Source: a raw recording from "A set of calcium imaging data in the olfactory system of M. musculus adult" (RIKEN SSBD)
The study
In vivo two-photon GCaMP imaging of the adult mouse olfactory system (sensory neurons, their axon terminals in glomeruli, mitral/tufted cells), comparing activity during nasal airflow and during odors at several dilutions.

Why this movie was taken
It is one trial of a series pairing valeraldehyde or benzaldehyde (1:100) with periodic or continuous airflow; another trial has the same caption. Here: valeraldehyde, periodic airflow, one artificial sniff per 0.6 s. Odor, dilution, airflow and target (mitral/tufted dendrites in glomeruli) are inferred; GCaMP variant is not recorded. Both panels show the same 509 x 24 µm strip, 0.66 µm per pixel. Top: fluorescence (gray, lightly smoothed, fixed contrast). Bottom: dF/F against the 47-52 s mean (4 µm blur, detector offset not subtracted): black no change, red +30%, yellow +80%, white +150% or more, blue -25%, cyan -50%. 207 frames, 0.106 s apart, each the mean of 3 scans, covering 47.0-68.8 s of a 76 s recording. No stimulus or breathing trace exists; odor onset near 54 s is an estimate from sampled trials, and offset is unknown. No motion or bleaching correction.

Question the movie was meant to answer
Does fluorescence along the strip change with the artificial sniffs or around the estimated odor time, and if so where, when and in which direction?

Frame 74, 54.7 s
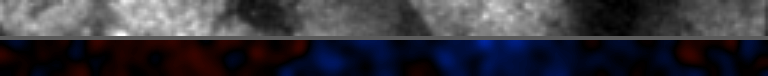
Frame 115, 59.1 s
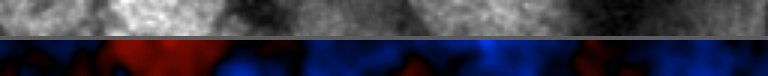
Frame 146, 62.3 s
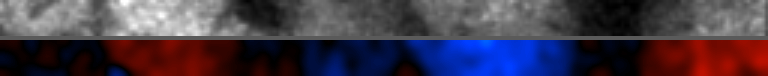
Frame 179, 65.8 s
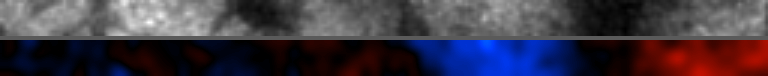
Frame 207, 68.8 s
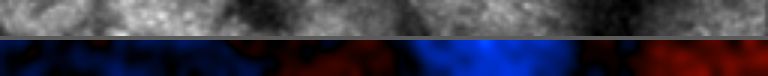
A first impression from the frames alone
Odor-excited glomerulus switches to deep, slowly recovering suppression within about one sniff. Seen: glomerulus 4 jumps at about 54.9 s, pulses once per sniff, then falls abruptly near 60.7-61.0 s. It keeps deepening until about 62 s and is still well below baseline at 68.8 s. Known: the time course is much slower than GCaMP decay, and post-odor responses of inverted sign have been described in mouse glomeruli (PMC13066794, cited in the notes). Inference: the fall removes activity that was ongoing before odor, through adapted sensory axons or lasting inhibition. A slow non-calcium part is also possible: blood-volume shading or a pH shift in the most active glomerulus could dim GCaMP for seconds, but the initial drop looks too fast for either alone.

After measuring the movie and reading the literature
Odor-excited glomerulus dims for seconds after odor ends
In all three trials with one odor, a single odor-processing unit in a mouse's olfactory bulb brightened, then fell well below its starting level within about a second of the odor's apparent end and stayed low for the rest of the excerpt, while in both trials with artificial sniffs it kept pulsing but at a changed time in the sniff.

The dimming of glomerulus 4 is real, and its cause is untested. In the main trial it rises by 42% at 54.8 s and adapts until its sniff-averaged level is at baseline by 58-60 s. It then falls from +7% to -24% between 60.44 and 60.97 s, reaches -36% near 62 s and is still at -27% at the end (gray panel). The lower panel, without black subtraction, gives about -22%. The fall comes 6.0 s after onset, probably the odor's end. The first reader's 'switch' needs a correction: mean excitation had already gone.

The event is confined to one glomerulus and covers it evenly. An abrupt fall occurs in 5 of 6 movies: deep in 3 of 3 valeraldehyde trials, one with continuous airflow, weaker in 2 of 3 benzaldehyde trials, and absent in trial 9, which only drifts. All movies show one field.

The drop has a time constant near 0.4 s in the three valeraldehyde trials; recovery, not seen to completion, fits 10-22 s. The speed suits a fall in calcium (inference). A single linear adaptation process fails by 3 s in 5 of 5 trials, although it mostly fits the first half second. Something slower outlasts the odor.

Sniff pulses continue during suppression, re-timed by 138 and 153 degrees in 2 of 2 periodic valeraldehyde trials, while the other glomeruli move by 15 degrees or less. Uniform dimming cannot do this. Stray light was tested: pulse amplitude drops about fivefold in both flanking gaps. Depth motion remains possible.

Across the four periodic trials, 6 of 16 glomerulus-trials shift by more than 130 degrees relative to glomerulus 5: glomerulus 4 after valeraldehyde, glomeruli 1 and 2 after benzaldehyde. This is not a simple rule. Glomerulus 4 undershoots after benzaldehyde without reversing, and glomerulus 2 reverses without undershooting. Glomerulus 4 also starts valeraldehyde trials brighter relative to glomerulus 1 and at a different phase than benzaldehyde trials, so residual valeraldehyde could have set an unusual 'before' state.

I conclude that calcium truly falls (about 75%). Adapted or residual-odor input, lasting inhibition and intrinsic adaptation are not separable; a slow non-calcium part of the tail is not excluded.

Suppression of odor-excited mitral/tufted glomeruli after odor is published (nearest: PMC13066794), and reduced glutamate drive accompanies suppression elsewhere (PMC8059884). The main finding is a clear new case of a known kind. What may be new is the lasting change in sniff timing, but the probable source paper was not readable. It merits flow and odor records, an inert fluorophore, axon imaging and more animals.

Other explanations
1. Sensory input, ongoing or from residual odor, falls below its earlier level through adaptation (about 35% as main cause). For: seconds-long recovery, valeraldehyde preference. G4/G1 brightness before odor is about 1.0 in valeraldehyde and 0.57-0.77 in benzaldehyde trials, and G4's pre-odor sniff phase also differs (106-117 deg against 8-54 deg relative to G5). The valeraldehyde 'baseline' may therefore be an odor-raised state. Needs axon imaging.
2. Lasting local inhibition or intrinsic adaptation (about 40% as main cause). For: undershoot outlasts onset adaptation. Nothing here separates it from 1.
3. Blood-volume, pH or other non-calcium dimming as main cause (about 10%; partial slow share about 30%). Against: fast drop, sharp confinement, re-timed pulses. Slow tail not excluded. Needs an inert fluorophore.
4. Depth shift or motion (about 3%). Against: neighbours unchanged. Trial 14 alone drifts 1-2 display pixels.
5. Bleaching (<1%). Against: abrupt; G4 baselines are similar in trials 14, 15, 16 (0.50, 0.47, 0.49).
6. For the phase change only: stray neighbour light or common motion left after G4's own signal is lost. Now tested: post-odor sniff amplitude is about 0.025-0.03 (trial 15) across G4 and drops to about 0.005 in both flanking gaps, with a sharp phase step at the G3 side; gap signals would need multiplying 1.4-2.9 times. Against stray light. For it: post-odor G4 phase equals that of the right-hand gap and of G1/G2, and G3 plus G5 signals fit it with R2 0.87-0.89, though with a negative weight for G3 (any two sinusoids of differing phase can do this). Depth motion cannot be excluded.

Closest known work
Nearest, opened: PMC13066794 (Moss et al. 2026). Same: mitral/tufted dendrite GCaMP in mouse glomeruli; ON-responding glomeruli are suppressed after odor for seconds. Differs: awake, free breathing; the keyword passages returned gave no sniff-phase analysis. What is left as possibly new is only the glomerulus-specific change in sniff timing after odor.
PMC8059884 (opened): suppressed mitral/tufted calcium is usually accompanied by reduced glutamate signal; mainly during odor.
PMC3610170 (opened): habituating glomerular sniff responses that did not fully return to baseline; sniff bursts at offset can mimic responses; passages read did not describe an undershoot.
PMC11908152 (opened): mitral/tufted suppression across concentrations, odor period.
PMC5719977 (abstract opening only): mitral cells adapt to continuous background odors.
PMC7378796 (abstract opening only): sniff-locking of sensory and projection neurons.
Patterson et al. 2013 PNAS, odor afterimage (not opened; reference 23 in PMC13066794).

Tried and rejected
Motion: registration and structure correlation; lateral motion rejected, depth motion not excluded. Global dimming or bleaching: neighbours and gaps measured. One linear adaptation kernel: rejected beyond the first second. Stray light as the source of post-odor pulses: amplitude profile falls about 5-fold in both gaps. Frequency error: in valeraldehyde trials pre and post frequencies agree (1.670/1.672; 1.675/1.6755 Hz); in benzaldehyde they agree less well (1.6705/1.6855; 1.6685/1.6875), so phases were also taken relative to G5, which cancels a clock error; shifts of 15-75 deg there are not relied on. Projection, averaging and excerpting: each frame is the mean of 3 scans, giving about 5.65 frames per sniff, identical before and after, so it blurs the pulse shape but cannot create a lasting step or a one-glomerulus phase change; 4 um blur and fixed contrast alter percentages only; the excerpt hides the end of recovery; averaging over G4 hides whether one cell type drops out. Gap G4-G5 ratios (display baseline 0.024) and absolute brightness across movies: not trusted.

